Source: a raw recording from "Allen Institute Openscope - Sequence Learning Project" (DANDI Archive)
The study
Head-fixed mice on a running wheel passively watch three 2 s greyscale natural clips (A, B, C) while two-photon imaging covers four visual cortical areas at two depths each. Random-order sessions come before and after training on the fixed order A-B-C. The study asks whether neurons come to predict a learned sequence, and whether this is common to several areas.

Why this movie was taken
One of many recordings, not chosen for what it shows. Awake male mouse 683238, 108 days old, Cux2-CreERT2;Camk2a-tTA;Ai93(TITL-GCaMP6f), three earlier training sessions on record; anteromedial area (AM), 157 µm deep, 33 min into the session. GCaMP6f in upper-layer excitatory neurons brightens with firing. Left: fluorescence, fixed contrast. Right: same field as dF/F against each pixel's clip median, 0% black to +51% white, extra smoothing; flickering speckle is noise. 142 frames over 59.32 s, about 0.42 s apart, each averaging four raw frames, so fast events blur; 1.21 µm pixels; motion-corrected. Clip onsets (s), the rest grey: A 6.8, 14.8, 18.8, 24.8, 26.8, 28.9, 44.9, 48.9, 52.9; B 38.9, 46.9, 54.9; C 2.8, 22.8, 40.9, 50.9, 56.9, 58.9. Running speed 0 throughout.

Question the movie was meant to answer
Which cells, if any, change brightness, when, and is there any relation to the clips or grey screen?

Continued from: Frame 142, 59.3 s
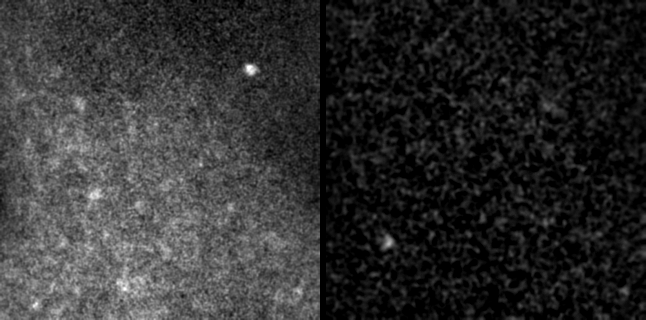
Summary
Upper-layer excitatory neurons in AM combine visual, cortical and thalamic input. When they spike, calcium enters and GCaMP6f brightens, then fades as calcium is cleared. In this stationary mouse, activity was sparse: usually zero to a few neurons stood out at once, and no clip lit the whole plane.

Within that sparse activity a handful of neurons followed the clips closely. Each A brought on a short sequence: an edge cell near 0.5 to 0.9 s, an upper neuron near 1.2 to 1.6 s, and a central cell as the clip ended. B recruited one neuron at 0.6 s and two others at 1.5 and 1.9 s. C drew mostly weak activity, with one lower-tissue cell active just after onset.

Other neurons fired in turn on the grey screen, for example at 1.3 to 2.5 s, 10 to 14 s and 31 to 39 s, so part of the activity was probably spontaneous. The strongest event, at 32.8 s, filled one neuron's soma and dendrites, and its soma took about 5 s to return to baseline.

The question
Yes: individual neurons clearly change brightness, and several do so at fixed points of a clip. The best link is with A. The upper neuron rose in all ten A presentations, including the one already running at 0.0 s and weakly in the one at 28.9 s, and not outside A. The central cell rose at the end of all ten, and the edge cell in eight of the nine whose early part was recorded. In B, the three neurons at 0.6, 1.5 and 1.9 s each rose in all three presentations, with the late pair weaker in the third. The C cell rose in five of six presentations, faintly in most, and once in B. These A responses came whether A followed grey, A, B or C, so they fit visual drive by clip content. In other work most recorded units in visual thalamus, V1 and AM–PM respond to particular movie segments, even in immobile mice (PMC10619982). Grey-screen bursts such as those at 10.5, 12.2 and 32.8 s show that clips are not required for firing. Prediction and the effect of training cannot be judged here.

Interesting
1. The 32.8 s burst spread through several dendrites. The dendritic signal fell to about a third in one frame and was gone by 34.1 s, while the soma stayed bright for seconds longer. Backpropagating spikes with faster clearance in thin dendrites could explain this. I am confident of the different time courses, less so of the mechanism, because the smaller dendritic signal reaches noise sooner. Faster imaging with simultaneous patch recording would test it.

2. Clip-locked neurons kept their timing while their response size varied: the upper A neuron's rises differed several-fold, and the late-B pair weakened on the third trial although the early-B neuron did not. A change of gain shared by all cells is therefore unlikely; cell-specific adaptation or chance variation in input may be at work. Many more trials and shuffled clip frames would help. The central end-of-A cell fired whichever stimulus followed, so it could encode late A content or, less likely, expectation of B; replacing the end of A would separate these.

3. The faint background followed the clips: it sank late in every A, rose early in B and C, and held nearly steady on grey. It changed almost evenly over bright and dark tissue, often recovered within one frame when A ended, and resting cells kept their contrast, so focus movement does not explain it. A similar time course in another mouse's AM recording (though not clearly in a PM recording) makes stray monitor light the likeliest source, with neuropil activity a lesser possibility. Imaging with the laser blocked would test it.

